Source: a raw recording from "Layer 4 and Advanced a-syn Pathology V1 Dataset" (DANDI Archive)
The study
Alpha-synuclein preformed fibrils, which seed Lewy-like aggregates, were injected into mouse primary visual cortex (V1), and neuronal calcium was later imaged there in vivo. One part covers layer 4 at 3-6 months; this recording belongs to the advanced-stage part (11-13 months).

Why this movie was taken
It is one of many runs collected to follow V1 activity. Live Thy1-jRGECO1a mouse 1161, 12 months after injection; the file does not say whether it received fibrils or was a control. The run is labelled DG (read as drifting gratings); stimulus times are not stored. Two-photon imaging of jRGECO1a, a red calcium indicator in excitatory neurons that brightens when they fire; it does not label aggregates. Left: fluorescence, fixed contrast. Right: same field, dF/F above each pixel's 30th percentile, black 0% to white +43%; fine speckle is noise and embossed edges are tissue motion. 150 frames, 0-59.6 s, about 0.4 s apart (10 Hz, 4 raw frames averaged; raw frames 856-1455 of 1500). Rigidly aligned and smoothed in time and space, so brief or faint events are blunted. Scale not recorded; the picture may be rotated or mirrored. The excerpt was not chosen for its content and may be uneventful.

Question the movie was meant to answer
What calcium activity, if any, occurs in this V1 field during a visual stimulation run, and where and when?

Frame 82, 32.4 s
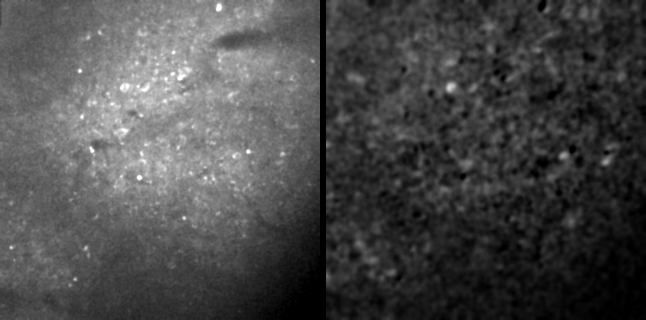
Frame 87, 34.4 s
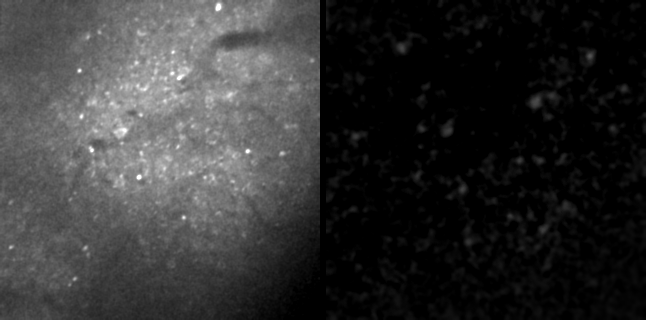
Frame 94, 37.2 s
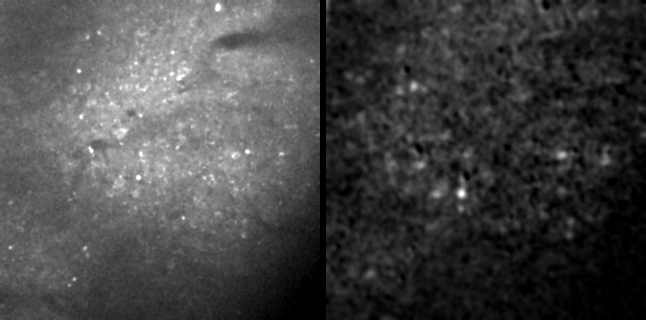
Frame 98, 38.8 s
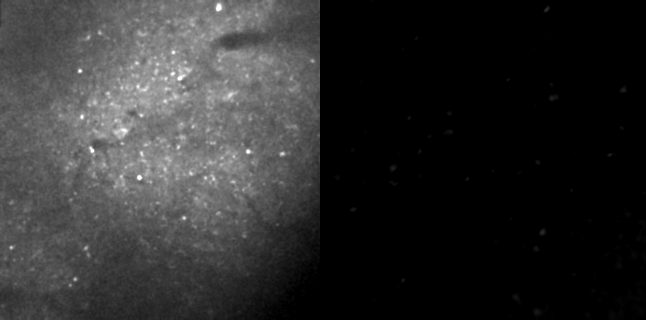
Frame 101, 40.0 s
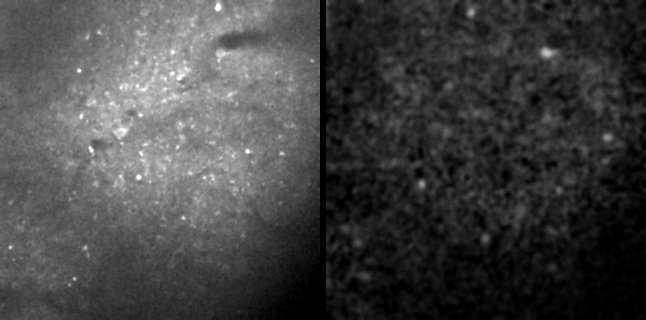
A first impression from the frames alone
An angular body seems out of step with the network: silent in shared rises, then raised as they wane. Frames: it is a dark dF/F spot in the rises at 0.8-1.6, 12.8-13.6 and 19.6 s. It then stands above its surroundings at 30.4, 34.0-34.4 and 42.4-44.0 s, when neuropil is falling or low, and is a dark spot again at 45.6-46.0 and 54.4-56.0 s. A faint signal also sits there in the deep lull at 6.8 s, and weakly beside a brighter neighbour at 59.2 s. By the notes it falls from about 24% to 15% above rest while neuropil peaks at 45.6 s. Inference: it could be a neuron suppressed by whatever drives the field, or one firing after stimulus offset. It did join the 48-50 s rise, so the relation is not strict. Slow focus drift could also give the mid-run gain.

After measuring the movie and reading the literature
One cortical cell weakly follows its neighbours' rises
One wedge-shaped cell in mouse visual cortex follows the brightness rises of the surrounding tissue far less than nearly all other bright objects in its field, in two recordings, but it is not reliably out of step with them, and what makes it brighten is unknown.

The decisive tests, against stimulus times, running and a z-stack, cannot be run, and a movement link I first favoured failed its specificity control. What remains is one weakly coupled cell.

A wedge-shaped, soma-like body left of centre was flagged as out of step with the network. In the early rises it is indeed a dark spot: when the surround stands 13-15% above baseline at 1.6, 13.6 and 19.6 s, the body stands within about 1% of its own. Later it is raised at 30.4 and 42.4 s while the surround is at baseline. Its coupling to the surround is the lowest of 163 objects (r = 0.56, median 0.95), and in a spontaneous run of the same field the same cell is the lowest of 153.

Weakly coupled is not opposed. Raw correlation is positive in both halves, and from each preceding trough the body rises in 10 of 11 peaks, though less than its surround in 11 of 11. A negative relation needs the whole surround subtracted, whereas empty vessel lumens show only 0.51-0.59 optical spill, near a published 0.6. At 0.5 the relation vanishes. After the steepest field falls the body is up in 7 of 14 (p = 0.73), so 'raised as they wane' is not a rule. Early suppression appears only at correction 0.6.

The raised epoch, 28-48 s, coincides with image jitter. The body follows jitter best of 163 objects here, but in the spontaneous run a bright spot beside a vessel follows it better (0.77 vs 0.71), so axial movement could contribute. In-plane jitter cannot: a static image moved by the measured shifts varies 1.2 units against 114.9 seen. The filled dim centre and an unrelated, uncalibrated depth proxy favour calcium.

Processing matters. Each frame averages four raw frames with further smoothing, hiding brief events and lags under about one second. The 30th-percentile baseline makes a low-firing cell look like a hole in dF/F. A 60 s excerpt holds few slow epochs. Clipping does not explain the trace. The projection did not create the weak coupling, but it helped create the look of opposition.

The record says nothing about this cell, and no source paper was found. The nearest paper opened already describes weakly coupled 'soloist' pyramidal neurons in mouse V1; only a single further example is added. Cause, cell type and any alpha-synuclein link are untested.

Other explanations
1) Suppressed by whatever drives the field (about 0.08). For: early slope 0.38 is below vessel slopes; at correction 0.6 early r = -0.49 (p about 0.00). Against: at 0.5 p = 0.10, at 0.4 p = 0.31; late and whole-clip r is not negative beyond nulls; it rises from trough in 10 of 11 peaks; no opposition in the spontaneous run.

2) Off-response (about 0.03). Proxy test using field falls: 7 of 14 up, p = 0.73. No significant lag. True test not possible without stimulus times.

3) Axial drift or movement producing the raised epochs (about 0.2). For: epochs coincide with jitter; a bright spot about 35 px away correlates even more with jitter in the spontaneous run; in this clip a bright, partly clipped spot (139,177) reaches 0.46-0.48. Against: axial proxy r = -0.09 and filled centre with unchanged surroundings; neighbours' median jitter correlation is -0.18 here and -0.03 there. The proxy is built from a texture difference between two runs, not a calibrated depth.

4) In-plane jitter: excluded as the cause. Moving a static mean image by the measured shifts gives SD 1.2 raw units against 114.9 observed (0.8 vs 112.0 in the spontaneous run).

5) Saturation or display: clipped bright puncta do have low slopes, but unsaturated pixels and the dF/F panel agree. The appearance of opposition does come partly from dF/F baselining and from over-subtraction.

6) Autofluorescent or lysosomal body (under 0.05): rises of 15-18% in a soma-shaped outline make this unlikely.

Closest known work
Nearest: PMC6557841 (opened by passages): two-photon calcium imaging in mouse V1; pyramidal cells range from weakly coupled 'soloists' to 'choristers', and one SST subtype is network-uncoupled and sensitive to brain state. Same: an active but weakly coupled V1 cell. Differs: typed cells, anaesthesia for part. Left as new: only this one example, in a Thy1-jRGECO1a mouse of unknown injection group.

PMC5289925 (opened by passages): V1 excitatory neurons correlate with locomotion from -0.30 to 0.81, stable between sessions. Differs: running measured; here only image jitter.

PMC5030095 (opened by passages): locomotion effects depend on context and cell type; excitatory cells largely unresponsive in darkness. Differs: running recorded.

PMC5519560 (opened by passages): vessel lumens set the contamination scale, typically 0.6, matching 0.51-0.59 here. Differs: no such single cell in the passages read.

PMC6181368 (opened by passages): Thy1-jRGECO1a mice; correction 0.7; lysosomal accumulation raises background. May explain inert puncta, not this cell.

PMC8643497 (opened by passages): cortical dysfunction after striatal fibrils; whisking-associated correlation increased. Differs: S1, GCaMP6s, population result.

PMC13171287 (search entry only, not opened): soloists and choristers in macaque V1/V4.

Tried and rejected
- Full surround subtraction: r = -0.41 with the field; rejected because vessel lumens show only 0.51-0.59 of the surround signal.
- Off-response and lag: field-fall test 7 of 14, p = 0.73; no lag above nulls.
- 'This cell alone follows brain jitter': first held (rank 1.0 in both runs, a check, where clipped objects were excluded), then rejected when clipped pixels rather than whole objects were dropped: second of 153 in the spontaneous run.
- Saturation as sole cause: rejected. In-plane jitter as cause: rejected by simulation.
- Sharpness as focus measure: mirrors neuropil (r = -0.92), so unusable; the texture proxy separates the two runs but is uncalibrated for depth.
- Stimulus locking: weak field rhythm near 4 s; no stimulus times, left open.
- Other run of this mouse: different field.

